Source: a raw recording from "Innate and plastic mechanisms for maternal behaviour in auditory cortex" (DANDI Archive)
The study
Isolated mouse pups emit ultrasonic distress calls, and virgin females can learn to retrieve pups while co-housed with a mother and litter. The authors imaged calcium in excitatory or inhibitory neurons of auditory cortex in female mice during pure tones, pup calls and calls made faster or slower, to ask how much call sensitivity is innate and how experience and oxytocin shape it.

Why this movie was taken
It is one of many recordings across mice, stages and sounds, not chosen for what it shows. Mouse NV28 (C57BL/6), a pup-naive virgin, was imaged in vivo by two-photon at baseline, before co-housing. One grey panel shows a calcium indicator (type not recorded) in inhibitory neurons; a cell brightens as calcium rises with firing. Pup calls with changed inter-syllable intervals were played, but sound times are not stored. The clip is an excerpt (raw frames 923-1156 of 2020, about 3.9 per second) lasting 58.11 s. A 7-frame (1.8 s) running mean and spatial smoothing blur fast events; fine flicker is photon noise. Motion and bleaching are uncorrected, contrast is fixed, the scale is unknown, and the picture may be rotated or mirrored.

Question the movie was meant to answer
Do inhibitory neurons in a naive female's auditory cortex change in calcium while tempo-morphed pup calls are played, and if so which cells and how?

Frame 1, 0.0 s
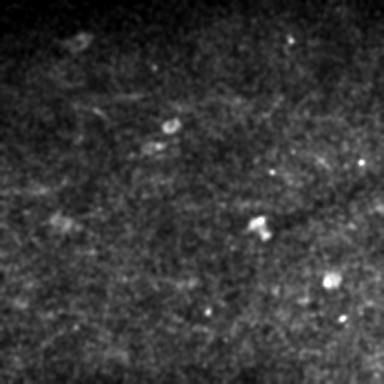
These are inhibitory neurons of the auditory cortex in a mouse with no pup experience. They are sparse, as expected: GABA-releasing cells make up only about a fifth of mouse cortical neurons. In other work, thalamic and local excitatory input drives them during sound, and their GABA limits how strongly and for how long nearby excitatory cells fire. Spikes open voltage-gated calcium channels, so the indicator brightens as calcium enters, then fades over a second or so as pumps clear it. Morphing the intervals between syllables asks whether these cells already follow the natural call rhythm before maternal experience and oxytocin could reshape them.

At this moment a few somata stand out from a dim mesh that is probably dendrites and axons. Two or three show a bright rim around a darker centre, the usual look of a healthy neuron whose indicator stays out of the nucleus; one of these has a dimmer neighbour. A two-lobed body and a compact, filled one are much brighter. They could be firing, but heavy indicator expression, an indicator-filled nucleus or autofluorescence would look the same. The isolated bright specks may be neurites cut in cross-section or autofluorescent granules. One frame gives level, not change, so a rise and decay must identify the active cells.

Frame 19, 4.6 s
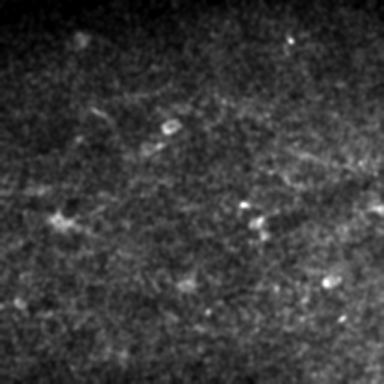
The brain has probably moved slightly in depth, so the imaging plane now cuts these interneurons at a different level, and most of the change need not be firing. Over about four seconds the two-lobed body and the filled soma dim, which alone could be calcium being cleared after a burst. Meanwhile the soma far across the field brightens and shows short tapering processes, probably the bases of dendrites of a multipolar interneuron; another soma, at the field edge, also brightens. Yet neurites change course, two compact specks fade and a new one appears beside the two-lobed body. The filled soma gains a darker centre while a formerly ringed cell fills in, as expected if the plane moves into one nucleus and out of another.

The brightest ringed cell barely changes, so it shows no clear response. My earlier test was too loose: a rise and decay counts as activity only if nearby structures keep their shape.

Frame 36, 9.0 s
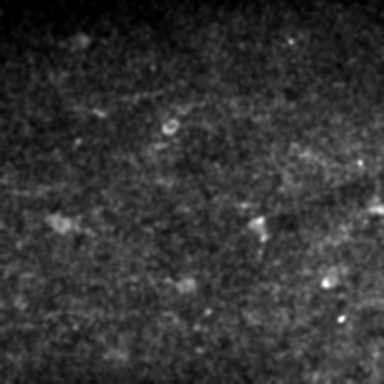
Two distant interneurons may share a brief rise in calcium here, although the tissue is still shifting in depth. The multipolar soma brightens to a peak between about 5 and 6 s, and a soma below the field's centre peaks near 6 s; both fall back by about 8 s. Common excitation could do this. Calcium entering the dendrites would also lift the multipolar cell's tapering processes out of the background, so their appearing and vanishing does not by itself prove movement. The rise does follow a change of plane, so it is only a candidate.

The compact speck beside the two-lobed body collapses within about a second, leaving a thin streak. A neurite cut obliquely and then along its side would do this, so an autofluorescent granule is now less likely there. The two-lobed body briefly shows two slender branches, then settles into a triangular soma joined to its lower lobe. It is therefore probably one interneuron with a thick proximal dendrite, not two cells.

The edge soma brightens further by about 7 s and gains a branch, without a decay. The ringed cell's neighbour fades over two to three seconds; calcium clearance or departure from the plane would both fit. The ringed cell keeps its dark nucleus and thins slightly, with no sign of a response.

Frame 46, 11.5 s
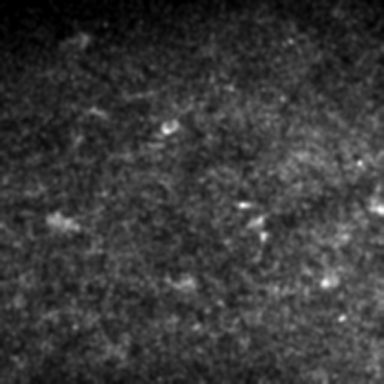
The neurite beside the two-lobed body brightens again in about a second, starting near 10 s, then holds until 11.5 s. A burst of calcium could do this, since it returns in the same place. However, the triangular soma next to it thins and dims over the same second while its lower lobe becomes brighter and more compact, so tissue moving back through the imaging plane explains all three better. The return also makes this neurite a stable structure that moves in and out of the plane. A darker gap now parts soma and lower lobe, so my reading of one interneuron with a thick dendrite is less secure; the dendrite may bend out of the plane, or the lobe may belong to another cell.

The ringed cell's rim thickens on one side and its dark nucleus narrows, as if cut nearer the nuclear edge. Two distant specks dim. No soma shows a convincing response to the calls.

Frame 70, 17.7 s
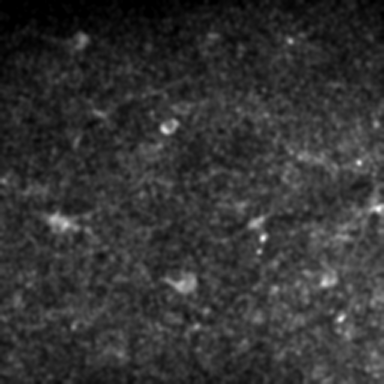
The multipolar soma and the soma below the field's centre brighten and fade together, so these two distant interneurons may share a calcium rise. Both climb from about 15 s, peak near 16.5 s at roughly one and a half times their starting level or more, and are falling by 17.7 s. Shared excitatory drive would do this. The multipolar soma regains its tapering processes, and the soma below the centre becomes a rounded body with one thick process, probably a proximal dendrite. Dendritic calcium would reveal these processes, but a cut nearer the cells' middles would too, so this remains a candidate. The ringed cell's rim evens out and its dark nucleus reopens without brightening, as some movement would explain.

The filled soma brightens near 15.6 s and dims by 17.7 s. That timing suits a small calcium transient, but its outline also changes, so it is only a candidate.

The neurite beside the triangular soma fades by 14.6 s, as another, beaded one across the field appears within a second and later weakens. The lower lobe is now a compact spot with a smaller bead beyond it, so it is more likely a swelling on a beaded neurite than a second soma.

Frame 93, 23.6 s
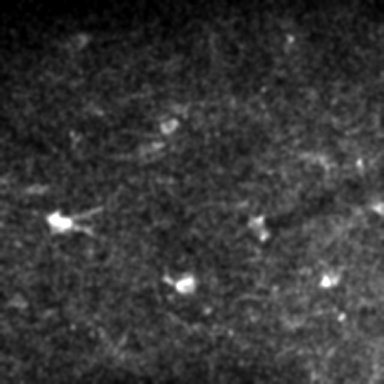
Two distant interneurons probably raise their calcium together here, in the best candidate for shared activity so far. The multipolar soma and the soma below the field's centre brighten by half or more between about 18.5 and 20 s, fall back partly by 21.5 s, then climb again from about 22 s to their brightest level by 23.6 s. Through both steps they keep the same outlines and processes. Near 22.5 s the surroundings resemble those near 18.5 s, with the filled soma no brighter and the triangular soma dimmer, yet the multipolar soma is about two-thirds brighter and the soma below centre over a third brighter. Depth alone does not easily explain that. Common thalamic or local excitation could drive both. In other work, movement also activates some auditory cortical interneurons [PMC6751373], so a shared rise need not be a call response.

From about 23 s the cortex begins to slide. The filled and triangular somata brighten as the edge soma dims, so their rise is better read as a new cut than as part of the shared activity. The ringed cell brightens modestly toward 21.5 s and is dim again by 22.5 s, while its neighbour reappears; this rules out a uniform gain in signal.

The triangular soma rejoins its lower lobe from 19.7 s, so a proximal dendrite is again more likely than a separate neurite swelling.

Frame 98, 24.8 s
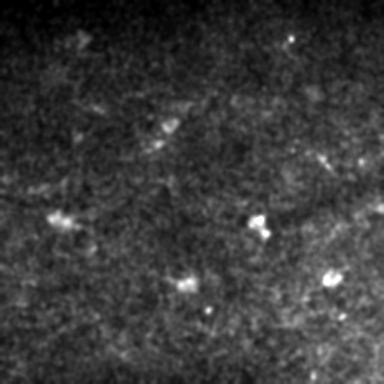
The cortex is displaced quickly here, so the end of the two interneurons' shared rise cannot be read cleanly. The multipolar soma fades by about a third in a second and loses both processes, while the soma below the field's centre holds its peak to about 24 s, then dims and turns from rounded to uneven. Calcium clearance fits this speed, but the whole field is moving at the same time. Their earlier rise, made before most of this movement and with steady outlines, still stands as the better evidence for firing.

Meanwhile the filled soma widens and gains a notch, and the triangular soma and its lower lobe brighten steeply as the edge soma dims. This reverses the exchange seen by 4.6 s, as if these cells lie at slightly different depths. Opposed firing is possible, since some cortical interneurons inhibit others, but compact specks emerging and a neurite sharpening into a streak at the same moment favour movement. The triangular soma's rise is therefore weak evidence for calcium unless it later decays with its outline unchanged.

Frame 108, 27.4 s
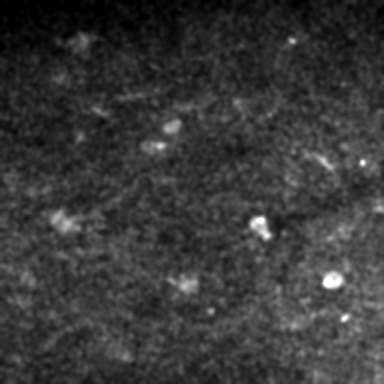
The tissue probably shifts in depth once more, mainly between 26.1 and 26.6 s, and the triangular soma shows no clean calcium decay. It dims modestly over that step, but the neck to its lower lobe thickens and its centre darkens, so calcium clearance cannot be separated from a new cut through the cell.

The filled soma is more informative. It opens into a clear ring by 25.3 s, then fills and brightens by 26.9 s. The ring shows that this cell keeps its indicator out of the nucleus, so the indicator-filled nucleus I first considered is now unlikely. A calcium rise could brighten its cytoplasm, but the ringed cell's dark nucleus also closes without clear brightening, as if both are now cut away from mid-nucleus.

The multipolar soma and the soma below centre keep fading together until about 25.8 s, then stay dim at less than half their peak. Clearance over about two seconds would fit the end of their shared rise, but the changing cut contributes too. One speck fades while another brightens and a distant neurite lengthens, again favouring movement for the rest of the field.

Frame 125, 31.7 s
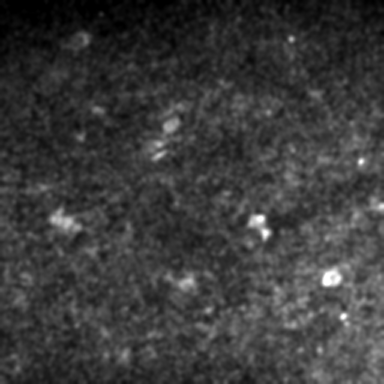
The tissue probably moves out of the imaging plane and partly back, rather than the interneurons falling silent and firing again. The filled soma dims sharply between 28.2 and 28.9 s, then recovers as a bright ring by 31.0 s. Calcium clearance and a new burst could follow this course, but the compact speck beside it fades and returns in step. Meanwhile the distant neurite vanishes by 28.9 s and does not return. The triangular soma and multipolar soma also weaken and recover, so shared drive is possible but not needed.

The ringed cell's dark nucleus opens as the filled soma dims, then closes as the filled soma becomes a ring. This weakens my earlier suggestion that both leave mid-nucleus together; they probably lie at different depths. The ringed cell's neighbour resolves into two short streaks, perhaps neurites beside its soma. A soma near the far corner now shows a rim around a dark nucleus, without clear brightening, so it too gives no sign of a call response.

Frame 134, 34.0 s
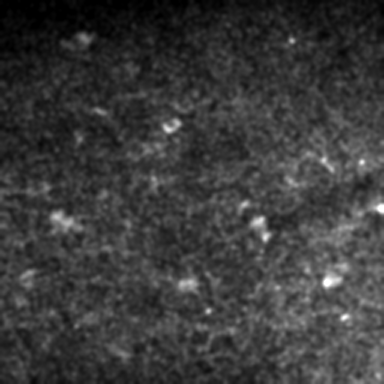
The tissue has probably slid to another depth between 31.7 and 33.3 s and then held there, so the interneurons again show new cuts rather than clear firing. The filled soma's ring closes and the cell shrinks toward one side and dims, while a faint patch appears beside it, perhaps a proximal dendrite or a neighbouring cell. Calcium clearance could add to the dimming but would not reshape the cell. Over the same period the ringed cell's dark nucleus reopens. This repeats the opposed exchange near 28.9 s and supports the two cells lying at different depths.

The edge soma brightens by 32.3 s and stays bright, which could be a calcium rise. However, a process extending from it comes into view at the same time, and a branched neurite sharpens nearby from about 32.8 s, so movement explains these together. The triangular soma and its lower lobe dim modestly while a short streak emerges beside them. The soma below the field's centre brightens by about a quarter to near 32.8 s and fades by 34.0 s, as the multipolar soma, bright until then, fades by about a fifth. They again change together, but the field is moving, so this is only a weak candidate for shared calcium.

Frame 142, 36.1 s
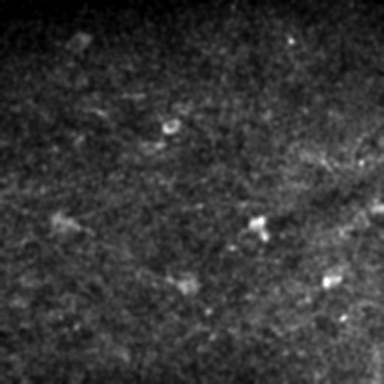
The tissue probably drifts to another depth again, mostly between 34.3 and 35.3 s, so most of these interneurons show new cuts rather than firing. The soma below the field's centre dims by 35.1 s, then recovers with a process on its far side from the triangular soma. The multipolar soma fades slightly but regains a tapering process. The far-corner soma again shows a dark nucleus, and the ringed cell's rim closes around its own.

The triangular soma is the best calcium candidate here. It holds its brightness until about 35.3 s, then brightens over less than a second, after much of the reshaping elsewhere, and largely keeps its outline. Firing could do this, but the neck to its lower lobe reappears, the streak beside it fades and a bead emerges on its other side, so movement remains likely. The renewed neck again favours a proximal dendrite. The edge soma dims and narrows, so its earlier rise gives no clean calcium decay.

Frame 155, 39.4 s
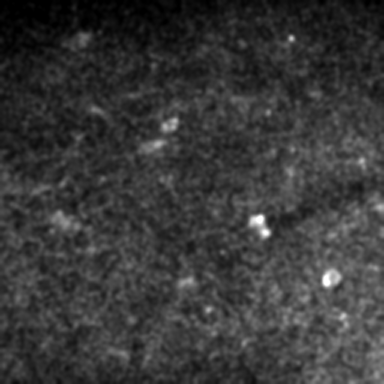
The tissue probably drifts slowly in depth and then steps further between 38.9 and 39.4 s, so the interneurons again give no clear calcium response. The filled soma opens from a notched wedge into a ring around a dark nucleus, as the ringed cell's nucleus narrows and its rim becomes uneven. This is the pairing seen at 31.0 s, as if the plane has returned near that depth. The faint patch beside the filled soma becomes part of the ring, so it was probably this cell's own far side, not a dendrite or neighbouring cell as I suggested.

The triangular soma peaks near 37.2 s, dims by about a quarter by 38.4 s, then brightens again by 39.4 s. The fall has the pace of calcium clearance, but the second rise comes with the step in depth, and the lower lobe dips and recovers in step, so neither is clean. The soma below centre and the multipolar soma dim as their processes disappear, while the ringed cell's neighbour gains an elongated outline. Calcium clearance could contribute to the dimming, but not explain all of this reshaping.

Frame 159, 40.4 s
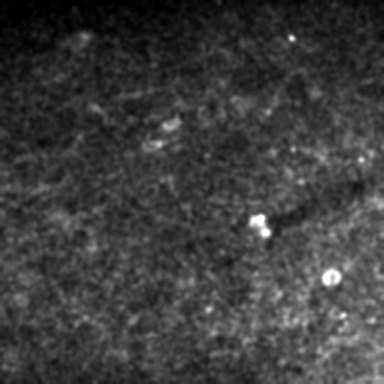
The cortex has probably moved back to nearly the depth cut around 25 and 31 s, and this explains most of the filled soma's brightening. Its rim brightens on all sides over about half a second from 39.4 s and stays bright at 40.4 s, while its overall outline hardly changes. Firing would brighten the cytoplasm this way and spare the nucleus. However, the ring is no brighter than at the two earlier visits, its nucleus narrows from a broad grey area to a small dark slit, and a faint process, probably a dendrite, appears from about 39.9 s. It is therefore only a weak calcium candidate.

A dark channel beside the triangular soma, probably a blood vessel without indicator, gains a short branch below the lower lobe. Firing cannot create that, so it favours movement. The soma below centre and the multipolar soma fade into the neuropil. With a similar cut near 31 s both were almost twice as bright, while the triangular and filled somata match within about 15%, so lower calcium in these two cells probably contributes and bleaching does not easily explain it. The ringed cell becomes a wedge as its neighbour opens into a partial ring, probably an obliquely cut soma rather than only neurites. The triangular soma brightens slightly further, without decay.

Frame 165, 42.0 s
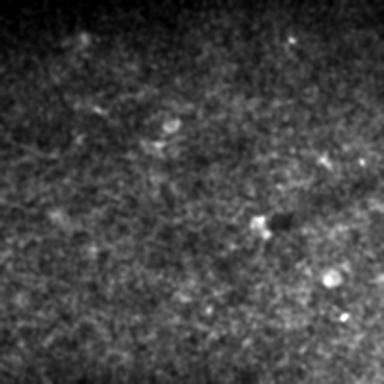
The cortex is probably moving steadily in depth through the imaging plane, and the neighbouring blood vessel now gives the clearest evidence. Its long dark channel shortens from about 41.2 s to a compact dark block beside the triangular soma, as if the plane is leaving the vessel's length and cutting it where it bends. Dilation or constriction would change its width rather than erase most of its length.

The filled soma's candidate calcium rise is therefore weaker. Its rim dims, mostly on one side, while the nuclear slit disappears and a bright patch remains on the other, so this is not the even fade expected of clearance alone. The triangular soma and its lower lobe finally dim over about a second, which resembles a calcium decay but coincides with the vessel's change.

The ringed cell reopens around its nucleus as its neighbour's partial ring breaks up. A branched neurite and the speck near the filled soma brighten, again favouring movement over a shared response.

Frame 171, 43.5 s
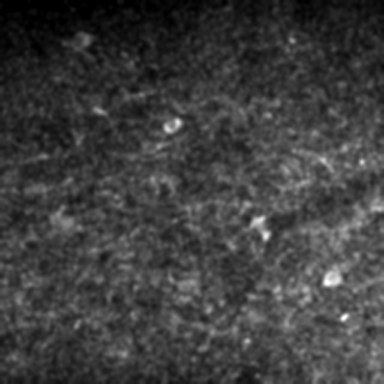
The cortex probably passes through another change of depth, mainly between 42.5 and 43.3 s, and the ringed cell gives a weak calcium candidate within it. Its rim brightens from about 42.8 s as the dark nucleus reopens, and both hold to 43.5 s. Firing would brighten cytoplasm and spare the nucleus, but a cut nearer mid-nucleus would also sharpen this contrast. Its neighbour breaks into thin streaks over the same second, favouring movement.

The blood vessel supports this: the dark block beside the triangular soma fades into a longer, fainter band bordered by brighter neuropil, so the plane is again grazing its length. The triangular soma keeps dimming, but it also thins and its lower lobe narrows, so this is not a clean calcium decay. The filled soma becomes angular while its brightest patch softens, and the branched neurite turns into a slender curve. The far-corner soma widens without clear brightening. No shared response to the calls is evident.

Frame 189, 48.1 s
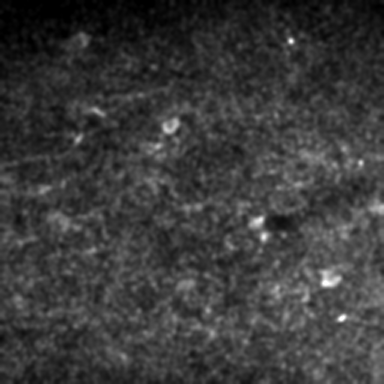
The cortex probably drifts slowly in depth for about three seconds, then returns toward the level cut at 42.0 s. The dark block of blood vessel beside the triangular soma re-forms by 47.4 s and darkens further by 48.1 s, as expected of fixed anatomy being revisited.

The ringed cell's calcium candidate weakens. Its rim fades from about 44.3 to 45.8 s while the nucleus stays visible, a pace that suits calcium clearance. Yet the filled soma loses its far side over the same period, a long thin neurite sharpens at the far edge of the field, and the rim then opens into a cup and regains its brightness by 48.1 s as the old depth returns.

The filled soma brightens by over a third between about 46 and 47.6 s. Firing could do this, but it becomes a notched wedge from 46.6 s, a shape seen before its ring at 39.4 s, and the edge soma brightens as the vessel block returns, so movement fits again.

The triangular soma holds its brightness but separates from its lower lobe. A thin process briefly extends beyond the lobe until 45.8 s, so the lobe is probably a thick stretch of dendrite weaving through the plane. No shared response to the calls is evident.

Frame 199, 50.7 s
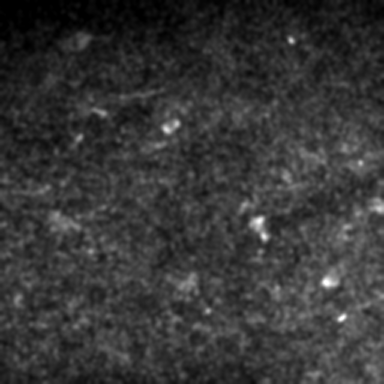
The cortex probably leaves the depth it had just revisited, stepping mainly between 48.9 and 49.4 s and then staying near a new level, so the interneurons again give no clean calcium response. The blood vessel's dark block beside the triangular soma lightens and merges into a longer, fainter band, as if the plane is grazing the vessel's length again.

The triangular soma regains a thick neck to its lower lobe by 49.9 s and looks slightly brighter to 50.7 s. The rejoining supports one cell with a proximal dendrite. Sustained firing could add brightness, but a fuller cut through that junction explains both, and a short neurite emerges on its other side at the same step.

The filled soma's notch closes, leaving one bright end and a dim far side; clearance alone would not fade it so unevenly. The ringed cell's cup becomes two lobes around a narrow nuclear slit, while the long thin neurite across the field disappears. The multipolar soma changes little.

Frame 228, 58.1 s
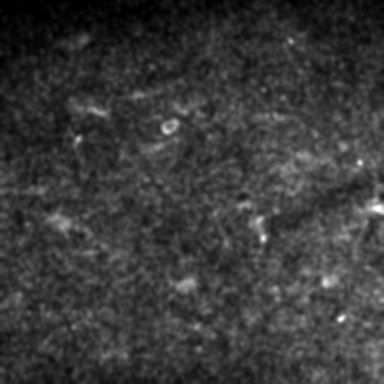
The cortex probably drifts slowly through depth again, and this last stretch brings no clean calcium transient in any interneuron. A neurite across the blood vessel from the triangular soma emerges by 52.0 s, peaks around 53.2 to 54.3 s and fades by 56.8 s. Dendritic calcium could rise and clear at this pace, but the neurite's visible course changes and its far stretch drops out first, as if it slides through the plane. The compact neurite beside the triangular soma also returns near 53 s, peaks by about 55 s and fades part way, as it did when it came into the plane twice near the start. The vessel meanwhile goes from a dark patch beside the triangular soma near 55 s to a long, clear band by 56.8 s.

The triangular soma dims and thins in two steps, near 52 to 53 s and 55.5 to 56.3 s, while its lower lobe stays bright, so this is not a simple whole-cell calcium decay. The edge soma brightens by 52 to 54 s, dips near 56 s and ends at its brightest as its processes extend, making it only a candidate for sustained firing. The ringed cell reopens into a complete ring without lasting brightening, the filled soma fades, and the soma below centre becomes compact. These opposed changes fit different depths. The final cut most resembles the one near 12 to 13 s, so the cortex has returned near an earlier depth. Without sound times or motion correction, this excerpt neither shows nor excludes call responses.

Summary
Auditory cortical interneurons are excited by thalamic and local input in other work, and their GABA restrains nearby cells. Firing lets calcium in and brightens the indicator. Here two kinds of change overlap: the tissue probably moves repeatedly in depth, and two interneurons probably also raise their calcium together.

At 0.0 s the triangular soma with its lower lobe and the filled soma are bright, then dim by 4.6 s as the plane changes. The multipolar soma and the soma below centre brighten and fade together near 5 to 6 s and near 16.5 s, then rise in two larger steps, at 18.5–20 s and 22–24 s, before falling by 25.8 s. From 23 s the cortex slides, and the triangular and filled somata brighten as the edge soma dims. Near 25, 31 and 40 s the field returns to almost the same cut, with the filled soma as a ring. A dark channel, probably a blood vessel, shrinks to a block at 42.0 s. By 58.1 s it is again a long band, the triangular soma is thin, the edge soma bright, and the cut resembles that near 12 to 13 s.

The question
Inhibitory neurons probably do change in calcium, but the movie cannot tie this to the calls. The best case is the shared, two-step rise of the multipolar soma and the soma below centre at 18.5–24 s. They keep their outlines, and between moments with similar surroundings, near 18.5 and 22.5 s, they brighten by about two-thirds and over a third while the filled soma does not. Their fall coincides with movement, so no decay is clean. In contrast, the triangular and filled somata largely follow the depth cut, and the edge soma partly does, so the triangular soma's rise after 35.3 s, the filled soma's rim at 39.4–40.4 s and the edge soma's late brightness are weak candidates, as is the ringed cell at 42.8–43.5 s. Axial shifts of a few micrometres can mimic or hide activity in awake mice, chiefly in small structures [PMC7318612]. Without sound times, call responses are neither shown nor excluded.

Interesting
1. The cortex returns near earlier positions rather than drifting one way. Posture, locomotion or arousal might move it and also alter interneuron firing. Movement is fairly certain, its cause a guess. Body and pupil video, a reference stack and a calcium-independent label would test this.

2. The multipolar soma and the soma below centre rise and fall together throughout the clip (correlation about 0.9), although they lie well apart. They may share an input or an interneuron type; movement activates VIP interneurons in auditory cortex in other work [PMC6751373], and their largest rise begins about a second before the largest sideways shift. Part of the match could come from a shared depth, so confidence is moderate. Sound times, running speed, a depth reference and cell-type labels would separate call drive, behavioural state and movement.

3. The triangular soma lies beside the probable vessel. Interneurons containing neuronal nitric oxide synthase control arterial width in other cortex [PMC7556878], so it might sense or affect local blood flow. The closeness is clear in this plane; the function is a guess. A vessel dye would confirm the channel, and simultaneous calcium and diameter imaging, then stimulating this cell, would test coupling.

